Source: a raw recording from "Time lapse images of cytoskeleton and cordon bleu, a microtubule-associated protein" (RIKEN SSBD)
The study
The authors ask how microtubules affect condensate formation and actin assembly by Cobl (cordon-bleu), an actin nucleator, at epithelial junctions. Besides cell recordings, they use purified proteins.

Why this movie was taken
It is one of a set of cell-free TIRF assays comparing actin alone, actin with full-length Cobl (with or without microtubules) and actin with the Cobl fragment D5. Here D5 (residues 1001-1337, the tandem WH2 domains; 100 nM inferred) was mixed with 1 µM monomeric rabbit muscle actin in polymerization buffer, without microtubules. Grey is actin, 20% labelled with Alexa Fluor 488; D5 is not imaged. TIRF shows only what lies close to the glass, which is coated with inactivated myosin to tether filaments; the buffer contains 0.5% methylcellulose. Single field, 82 µm wide (0.16 µm per pixel), room temperature; 91 frames, 10 s apart, 0 to 15 min. The delay between mixing and the first frame is unknown. The file appears already background-subtracted and is lightly smoothed, without bleach or drift correction. Contrast is fixed within this movie, so brightness cannot be compared with the others.

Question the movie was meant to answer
How does actin assembly proceed over time when the WH2-containing D5 fragment is present without microtubules?

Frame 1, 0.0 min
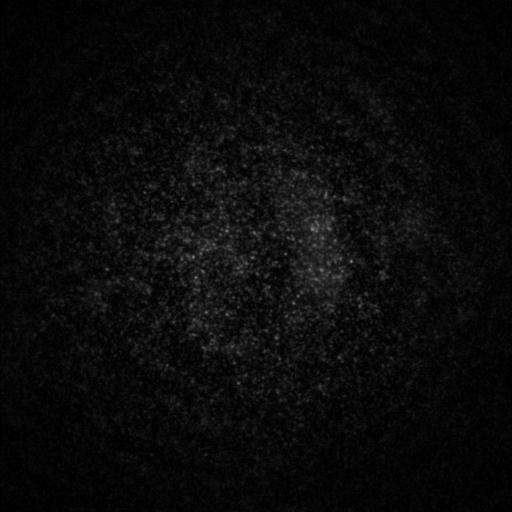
Actin is still almost entirely unpolymerized here: the glass carries diffraction-limited specks and haze but no clear filaments. The specks are probably labelled monomers or tiny oligomers at the surface, though some could be newborn filaments too short to resolve. Their concentration in the middle of the field probably reflects uneven illumination, so it should not be read as local assembly.

The system is purified actin with D5, the WH2-containing part of Cobl. Actin monomers form dimers and trimers that fall apart quickly, so spontaneous nucleation is slow. Once a nucleus survives, 1 µM actin is well above the barbed-end critical concentration of about 0.1 µM, and in other work filaments at this concentration lengthen by roughly 1–2 µm per minute. Each WH2 motif binds a monomer, and Cobl's tandem motifs are thought to hold several together as a nucleus. WH2 proteins can also sequester monomers or sever filaments, depending on their ratio to actin, so net stimulation is not guaranteed.

The experiment asks when filaments appear, how many start and how fast they grow, without microtubules or the rest of Cobl. Inactivated myosin and methylcellulose keep filaments near the glass. The unknown mixing delay means that this frame does not give the true lag.

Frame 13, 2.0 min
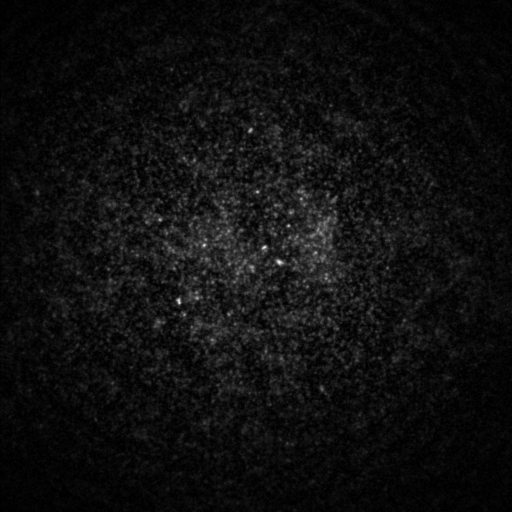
The first candidate short filaments are now at the glass, so some actin may have passed the nucleation barrier, although most still appears unpolymerized. Four compact actin particles, some slightly elongated and up to about 1 µm long, stand out at 2.0 min and were not evident 20 s earlier. At the 1–2 µm per minute expected from other work, a filament would add only about 0.3–0.7 µm in that time. They therefore probably landed or were captured by the inactive myosin after starting in solution, or grew from seeds too dim to see. Small aggregates remain possible, and only elongation in later frames would settle it.

A fainter speck, visible from 1.3 min, stays in place without lengthening, so it is an adsorbed oligomer or aggregate rather than a growing filament so far. The general haze rose early, probably from actin gathering near the glass or a focus change. With so few particles, D5 has not produced an obvious burst of nucleation here.

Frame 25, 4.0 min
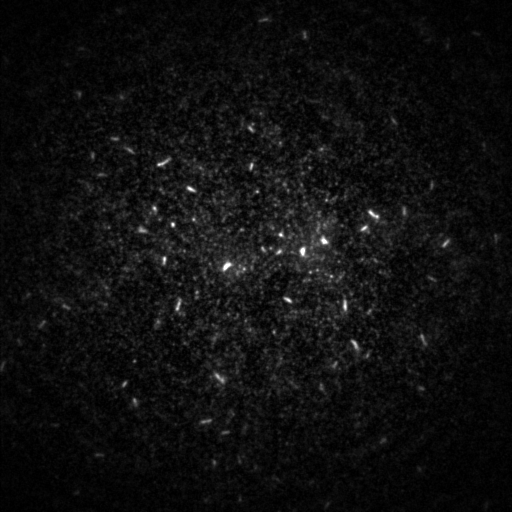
Actin is now clearly polymerizing: the four candidates at 2.0 min have become roughly 65 short filaments, mostly 1–2 µm long, spread across the field. The rise is not steady, with about 15–25 filaments until 3.0 min and more than 40 from 3.3 min on. One of the 2.0 min particles stays in place and lengthens from about 1 to just over 2 µm, which supports its being a growing filament rather than an aggregate. Its rate, roughly 0.5 µm per minute, is slower than expected, perhaps because D5 holds some monomers, although blur makes this uncertain.

Some filaments appear within 20 s already 2 µm or longer, too fast for growth at the glass, so they probably formed in solution and were then captured. Several pivot or disappear, suggesting loose or single-point tethering. The count therefore combines nucleation with capture, and D5's contribution cannot be judged without the actin-alone movie. A few brighter, stubbier particles could be overlapping filaments or small bundles.

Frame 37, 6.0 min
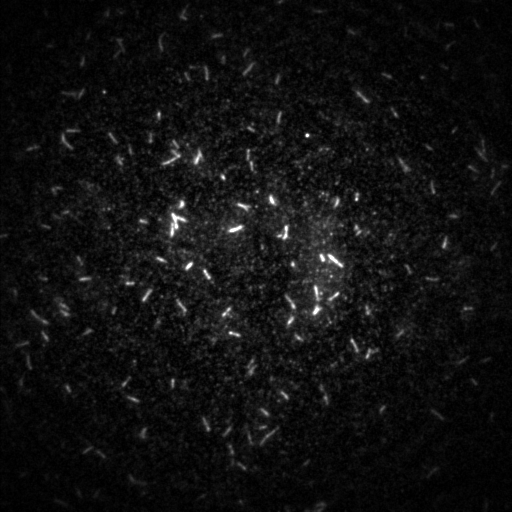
Actin filaments are accumulating at the glass faster than individual filaments lengthen: the count rises steadily from about 65 to about 140, while most are now only about 1.5–3 µm long. Two processes probably add up here, continued nucleation and capture of filaments formed in solution. New arrivals are often already 2 µm or longer, and several bright ones vanish within 20 s, so attachment is still reversible.

A filament that stays in place near the centre lengthens from about 1.5 to 2.5 µm, again roughly 0.5 µm per minute, while several other stationary filaments hardly lengthen. Slow or paused elongation would fit D5 holding monomers or slowing end growth; a smaller pool of active actin is an alternative.

Some filaments now form V-shaped or clustered groups. Neighbours arrive separately and then touch or cross, so these look like overlaps or loose association rather than branching, and no branching factor is listed in the mix. One round, bright particle has appeared without lengthening, probably an aggregate.

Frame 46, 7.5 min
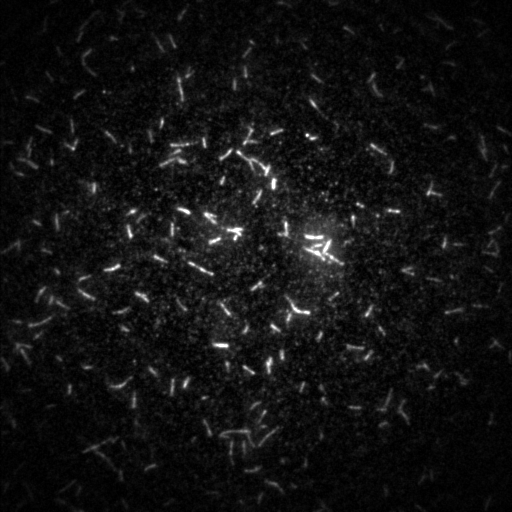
Actin polymer keeps building up, and the filaments now begin to meet one another: the count rises from about 140 to roughly 190. Most are about 2–3 µm, with a minority reaching 4–5 µm, so extra polymer still comes from nucleation plus capture as well as elongation. One stationary filament lengthens from about 1.7 to 2.3 µm, again near 0.4 µm per minute, but others barely change, among them the filament left of centre that had doubled in length between 2.0 and 4.0 min. A roughly 4 µm object that appeared at 6.5 min is no longer a minute later. Some ends may therefore be growing very slowly or have paused, whether through D5 or limited active actin.

The larger gains come in jumps. A bent filament below the centre gains an arm of over 2 µm within 20 s, too fast for monomer addition, so a second filament probably landed against it; end-to-end annealing is possible. Near the centre, several filaments gather into a bright cluster that keeps rearranging, which suggests loose contacts, probably aided by methylcellulose crowding, rather than D5 crosslinking or branching.

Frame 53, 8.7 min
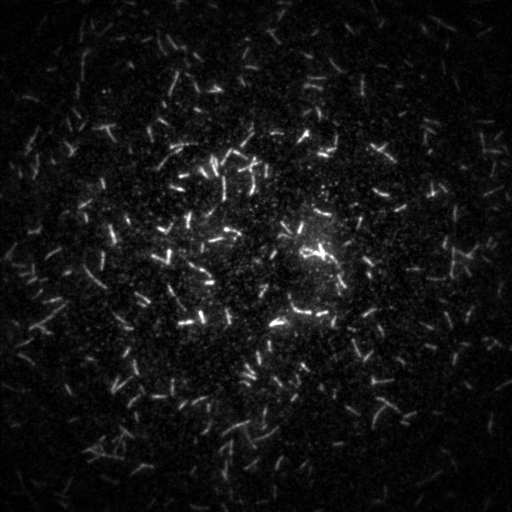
Actin filaments are still accumulating mainly through new arrivals rather than visible end growth: the count rises from roughly 190 to about 225 and the total filament length by about a third, while most single filaments remain about 2–3 µm long. Several that stay in place hardly lengthen over 1.2 min, including one of about 4.4 µm left of centre, which bends instead, and the bent filament below the centre. At 0.5 µm per minute each should have gained about 0.6 µm, close to what blur can hide, so very slow or stalled ends remain possible.

Capture is still reversible. Bright filaments of 1–2 µm land and are often gone 10–20 s later, whereas dimmer ones persist, perhaps because they have photobleached. A small side arm on the bent filament detaches while its neighbour stays, which supports overlap rather than branching.

Longer structures arise where filaments abut. One left of centre reaches about 4.5 µm after another arrives at its end, but annealing is unproven. The central cluster briefly becomes star-shaped, then loosens, so its contacts are probably weak.

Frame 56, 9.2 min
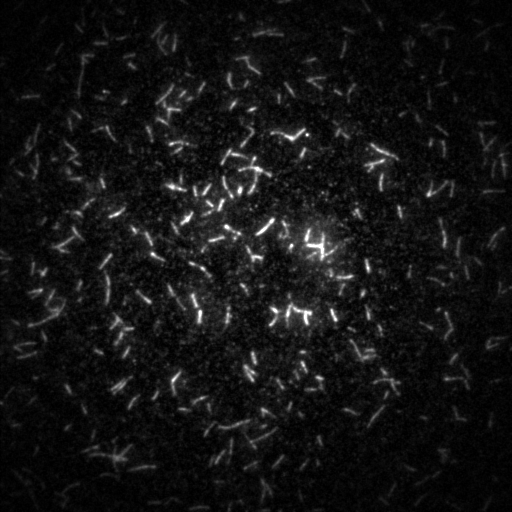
Actin filaments land, shift and let go at the glass over these 30 s while the assembled polymer keeps growing: separate objects stay near 220 because new filaments now touch old ones, but their total length rises by about 7%. A filament nearly 4 µm long just right of centre is captured whole within 10 s, so it must have assembled in solution.

Left of centre, the bending filament of about 4.4 µm aligns with a neighbour into a continuous-looking structure of about 8 µm, which separates again by 9.2 min. This resembles temporary end-to-end contact, not stable annealing. Severing at the junction is another possibility, since WH2 proteins can sever filaments, but the pieces roughly match those that joined.

Several persistent filaments keep their length, although 0.5 µm per minute would add only about 0.25 µm here, so slow growth cannot be excluded. The central cluster compacts, then opens into separate rods, while others gather around the bent filament below. Such quick rearrangement again favours weak contacts, probably aided by crowding, over D5 crosslinking.

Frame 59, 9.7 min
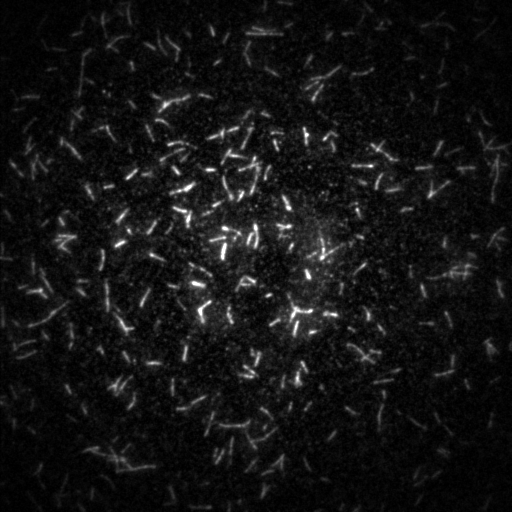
Actin filaments at the glass are in rapid exchange with those in solution: separate objects stay near 220 and typical lengths near 2–3 µm, although many individual filaments have been replaced, and total filament length creeps up by about 3%. Two populations separate more clearly. Dimmer filaments above the centre hold their positions and lengths, so they are probably firmly tethered. Brighter ones come and go: the nearly 4 µm filament captured by 9.2 min shifts or is replaced within 10–20 s and is gone by 9.7 min, and a bright pair next to it at 9.5 min also fails to persist. The bright ones are probably recent arrivals not yet bleached, though overlapping pairs would also look bright.

The central cluster loses its bright rods while a dimmer pair stays, and an angled structure of about 6 µm near it splits within 10 s. Loose contacts letting go explain both better than stable crosslinking, although D5 severing cannot be excluded. Thirty seconds is too short to measure slow end growth.

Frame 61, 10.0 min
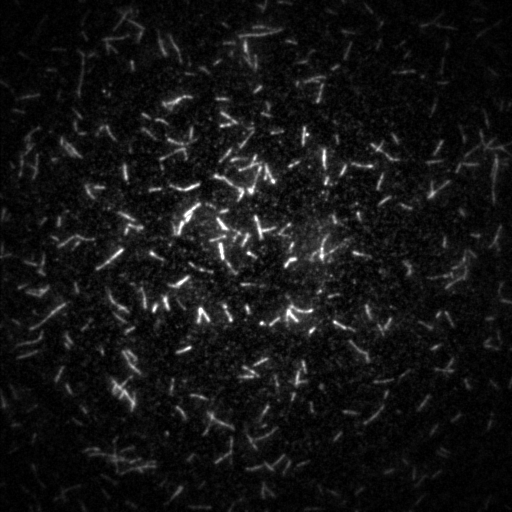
Actin filaments are now pairing end to end more often, but these pairs do not yet look like permanent annealing; separate objects stay near 220 while total filament length keeps rising. Above and left of centre, two filaments lying in line close up into a continuous arch of roughly 8–9 µm within 10 s, and by 10.0 min its outer part has gone.

Other pairs carry a brightness step that marks two separate filaments. Near the centre, a bright rod of about 3 µm, already present at 9.7 min, gains a dimmer tail that had lain beside it at 9.8 min. A straight structure of about 5 µm left of centre likewise has a bright and a dim segment. Such jumps are too fast for monomer addition. Crowding by methylcellulose probably helps align the filaments, and no D5 effect is needed.

Long filaments near the edges hold their length, but 20 s of growth at 0.5 µm per minute would add only one pixel.

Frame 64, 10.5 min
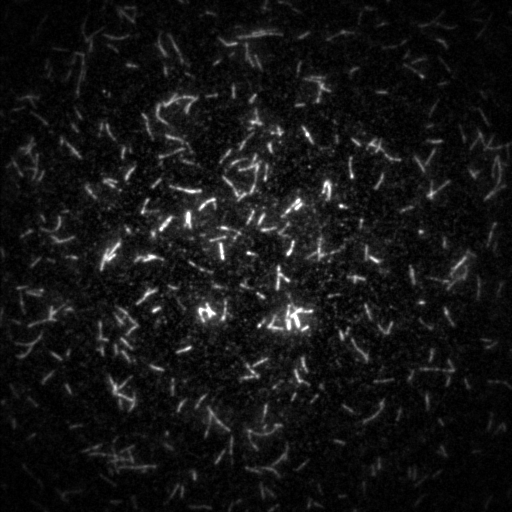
Actin filaments are bunching locally at the glass, while separate objects stay near 220, most filaments remain about 2–3 µm long and total filament length edges up by about 3%. Below the centre, two groups of bright filaments that were V-shaped or loosely spread become compact clusters, with the tightest packing appearing within the last 10 s. Incoming filaments probably land beside those already held, and methylcellulose crowding favours their contact; crosslinking by D5 would need the clusters to last.

End contacts remain reversible. The bright rod near the centre loses its dim tail within 20 s but keeps its own length of about 3 µm, confirming that the tail was a separate filament. Above and left of centre, a curved structure of about 9 µm appears in 10 s, too fast for monomer addition, so filaments probably joined or overlapped there.

Above the centre, dimmer filaments persist and outline an open loop touching end to end. Their stability suggests firmer tethering, and their angled contacts need no branching.

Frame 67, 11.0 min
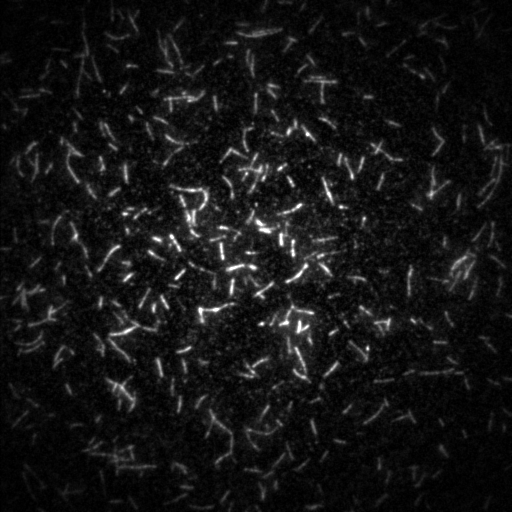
The two compact actin clusters fall apart, so their filaments were held by weak contacts; lasting crosslinks by D5 now look less likely. Both clusters below the centre loosen within 10 s of 10.5 min: the left one opens into separate rods, then a V, and the right one thins to a few rods. The 9 µm arch above and left of centre is also gone by 10.7 min, again arguing against stable annealing.

New contacts replace them. Left of centre, a curved filament lies just off the end of a roughly 5 µm filament at 10.8 min, and by 11.0 min the two form a continuous hook of about 9 µm. Annealing or simple overlap could explain this; persistence would help decide.

The open loop above the centre loses its end contacts, yet its filaments stay where they were and only pivot, which fits firm tethering with weak touching ends. Separate objects stay near 230, but total filament length gains about a tenth in 30 s, so polymer is still accumulating. A steady rod near the centre keeps its length of about 3 µm, although 30 s is too short to exclude slow growth.

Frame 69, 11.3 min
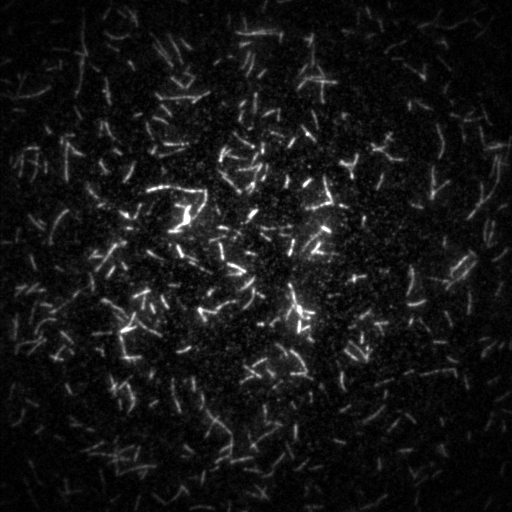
Actin filaments keep joining into larger assemblies through contact between whole filaments, while separate objects stay near 225 and total filament length rises by about 3% in 20 s. Left of centre, the 9 µm hook survives and lengthens to about 14 µm. A bright filament of nearly 4 µm arrives in line with its outer arm within 10 s, leaving a narrow gap, and then shifts inward until the two look continuous. Monomer addition is far too slow for this. The hook's 20 s survival makes annealing somewhat more plausible, but overlap remains possible.

Inside the hook, separate rods gather into a zigzag, then a compact bright cluster. Below and right of centre, filaments repack close to where a cluster loosened at 10.5–10.7 min. Such repeated gathering suggests that a few tethered filaments act as local landing sites, with methylcellulose favouring side-by-side contact; weak crosslinking by D5 cannot be excluded. The steady rod near the centre remains about 3 µm long, but 20 s cannot reveal slow growth.

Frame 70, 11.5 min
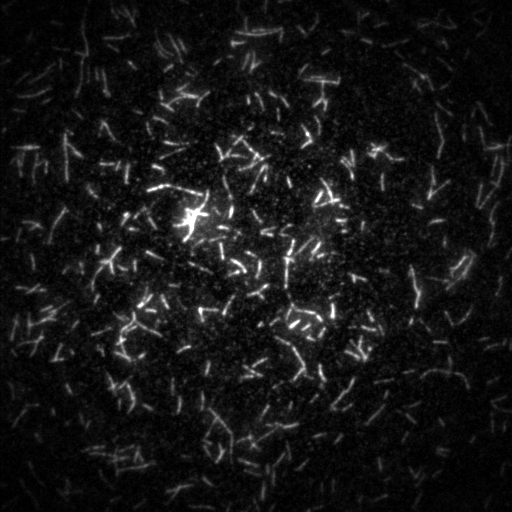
Actin filaments are gathering onto an existing cluster while another comes apart, so local bundling and release run side by side within 10 s. Inside the hook left of centre, the compact cluster grows into a much brighter star, with arms of about 1–3 µm pointing in several directions and a haze around it. The arms are about as long as the neighbouring single filaments, so whole filaments probably piled up there, some slightly above the glass. Nucleation from one D5-rich spot would also look star-like, but monomer addition could not build such arms in 10 s.

A narrow gap now opens at the hook's corner, which weakens the case for annealing there; the outer arm stays continuous at nearly 9 µm. Below and right of centre, the packed cluster loosens into separate rods and a chain. The steady rod near the centre remains about 3 µm long, and the total shows no clear change. Whether the star lasts will test for D5 crosslinking against crowding.

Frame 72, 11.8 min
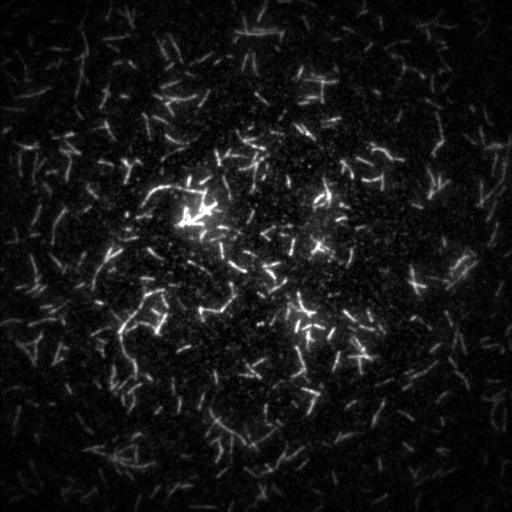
Actin in the star left of centre rearranges rather than disperses. By 11.7 min the star opens into bright arms, one pointing away from the hook, and by 11.8 min it has refolded into a zigzag of rods. It therefore outlasts the clusters that loosened within 10 s, but its filaments still pivot and slide, so they are probably held by weak contacts at a few tethers. Loose, exchanging D5 crosslinks remain possible; a rigid bundle or a single radiating nucleus fits less well.

The hook's outer arm gains roughly 2 µm within 10 s, too fast for monomer addition, so another filament probably joined its end. The corner gap closes again. Below the hook, rods join stepwise into a kinked chain of over 15 µm, whose bends suggest separate filaments touching. Elsewhere such contacts fail: toward the right edge, a chain spanning about 17 µm at 11.7 min is broken 10 s later, and a straight chain near the centre has split. Total filament length still edges up, by about 3%.

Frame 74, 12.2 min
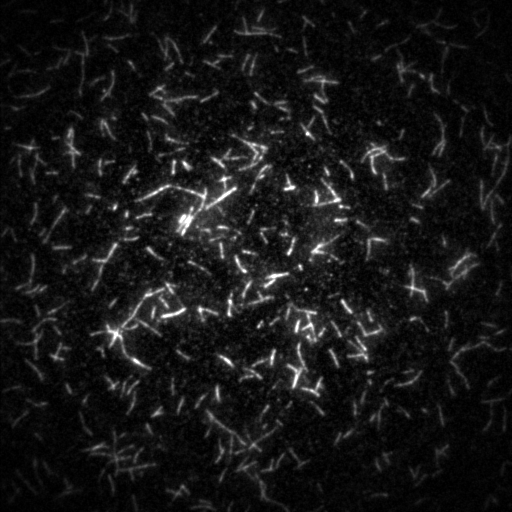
Actin in the bright assembly inside the hook is coming apart and lining up side by side. Within 10 s its zigzag opens into two rods forming a narrow V. By 12.2 min it has separated into a compact bunch of roughly parallel rods and a straight structure of about 6 µm. The assembly lasted longer than earlier clusters but still loses members, which fits methylcellulose crowding; weak D5 crosslinks remain possible.

The hook itself persists, but its smooth outer arch becomes two straighter segments meeting at a kink. That suggests a flexible joint between filaments rather than a fully annealed one, although bending around a tether could look similar.

Below it, the kinked chain keeps its upper arm while the lower arm swings outward, and a new star forms at the bend within 10 s, probably from whole filaments gathering at a tether. The star near the centre loosens into a V, and a nearby kinked chain breaks up. Total filament length creeps up by about 3%, so slow net accumulation continues beneath the much faster rearrangement.

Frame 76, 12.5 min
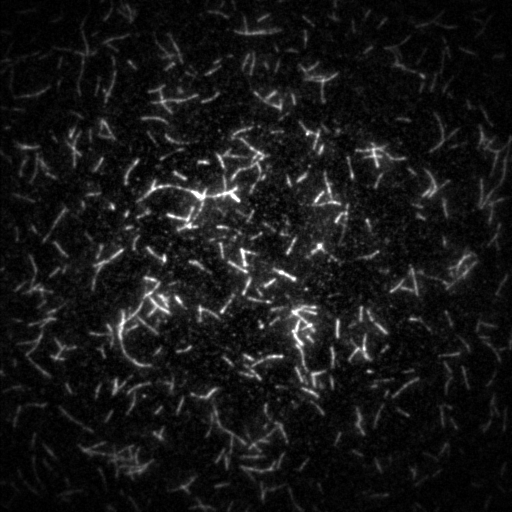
Actin filaments continue to swap partners, and two joined structures hold through 20 s while others form and fail within 10 s. The hook's outer arch loses its kink by 12.3 min and is smoothly curved again at 12.5 min, so that kink was transient and is weaker evidence against annealing than I suggested. The neighbouring straight filament structure swings onto the corner, making a continuous-looking assembly of about 17 µm; pivoting of whole filaments explains this better than monomer addition. Below it, the parallel bunch splays into a star and then separate rods.

In the lower chain, the star's arms fold along the bend, leaving a smooth, bright curve, probably filaments aligned side by side by methylcellulose crowding. By contrast, rods near the centre form a line of about 14 µm by 12.3 min that is broken 10 s later. Below and right of centre, rods pack into a bright zigzag. This mix fits weak contacts around tethers, though loose D5 crosslinks remain possible. Total filament length continues its slow rise, by about 2%.

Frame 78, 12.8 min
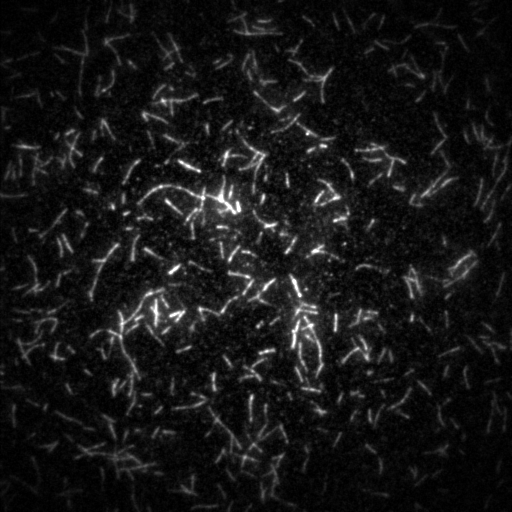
Actin filaments are releasing and swinging at their contacts, so the compact groups open up while one long structure holds. The hook's outer arch left of centre stays smoothly curved, and its continuous-looking assembly remains about 17 µm long. Bright side rods leave the arch, making it thinner and more even, while others regroup at its far end. That survival makes annealing more plausible along the arch, though filaments held end to end remain possible.

In the lower chain, the smooth bright curve lasts less than 10 s: its lower arm kinks by 12.7 min, then straightens downward, while the rods packed at the upper end disperse. Below and right of centre, the bright zigzag opens into an elongated loop, whose new side of roughly 9 µm appears within 10 s, too fast for monomer addition. Pivoting or arriving filaments explain it better, and the loss of packing again favours crowding over firm D5 crosslinks. Total filament length rises by about 6%, so assembly and capture still add polymer.

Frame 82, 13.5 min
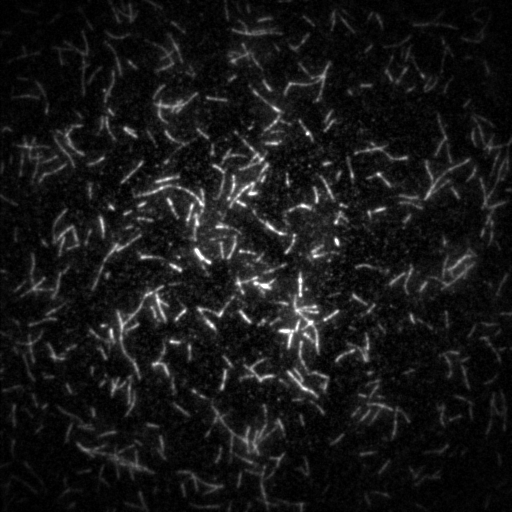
Actin filaments keep pivoting and changing partners, but some contacts outlast this 40 s interval. The roughly 17 µm hook assembly breaks by 13.0 min, when its bright rods separate from the outer arch; I therefore gave its survival too much weight as evidence for annealing. The arch alone, about 11 µm, remains curved to the end, so annealing is still possible there. In the lower chain, both long arms persist while side rods leave, suggesting that a few tethers hold a backbone and visitors exchange around it.

Below and right of centre, the loop opens at its lower end by 13.0 min, yet its two long sides stay in place. At 13.5 min bright rods land across the left side and form a star within 10 s, so visitors gather on a lasting framework. The small comb of parallel rods at its top persists throughout, so weak D5 crosslinks cannot be excluded, although tethering and methylcellulose crowding suffice. The rod just above pivots but stays near 3.5–4 µm, with no elongation beyond blur. Total filament length still edges up, by about 3%.

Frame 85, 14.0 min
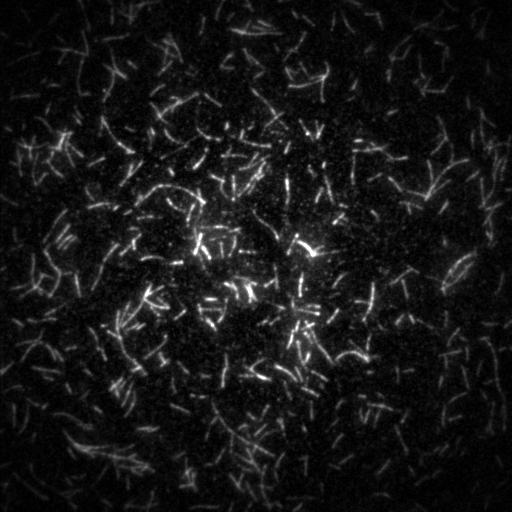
Actin filaments keep exchanging around a few lasting structures, while total filament length rises by about 3%. The star below and right of centre loosens within 10 s into separate rods, so its packing was brief, while the two long filaments beneath it and parts of the parallel comb above it remain. The roughly 11 µm arch also holds as the rods beside it leave; its persistence fits annealing, though tethered filaments touching end to end could look the same.

To its lower left, a filament structure of about 8 µm gains 2–3 µm by 13.8 min and loses it 10 s later, probably a transient end contact; D5 severing cannot be excluded. In the lower chain, rods fan out from the upper end and from the bend, again suggesting gathering at tethers. Toward the right edge, filaments that have lain side by side at one site since about 9.8 min bow apart and touch at both ends from 13.7 min, forming a narrow loop of nearly 8 µm. Some side-by-side contacts therefore last more than 4 min. The rod above the comb stays near 3.5–4 µm, with no measurable elongation.

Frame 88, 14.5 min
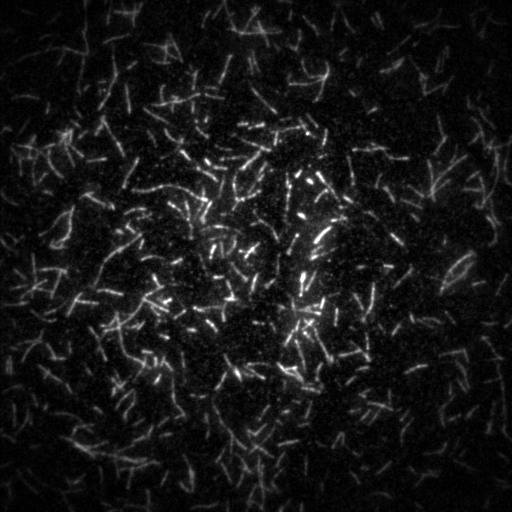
Actin in the long arch now behaves like one flexible filament: its inner end stays anchored while its free end swings outward between 14.2 and 14.5 min, turning the arch into a shallow S. The length stays near 11–12 µm, with no visible break or kink, so annealing is more plausible here than in any earlier structure. Filaments overlapping over some distance could still bend this way.

Around it, actin keeps exchanging. Inside the old hook, bright parallel rods gather by 14.3 min and most are gone 10 s later, while dimmer neighbours stay. Right of centre, a tight bright group separates into spaced rods, and filaments beneath the comb pack into a star that also loosens within 10 s. The comb survives, and so does the narrow loop toward the right edge, whose paired filaments have now held their site for more than 4 min. Stable tethers probably hold these, though weak D5 crosslinks remain possible. Total filament length rises by about 3%.

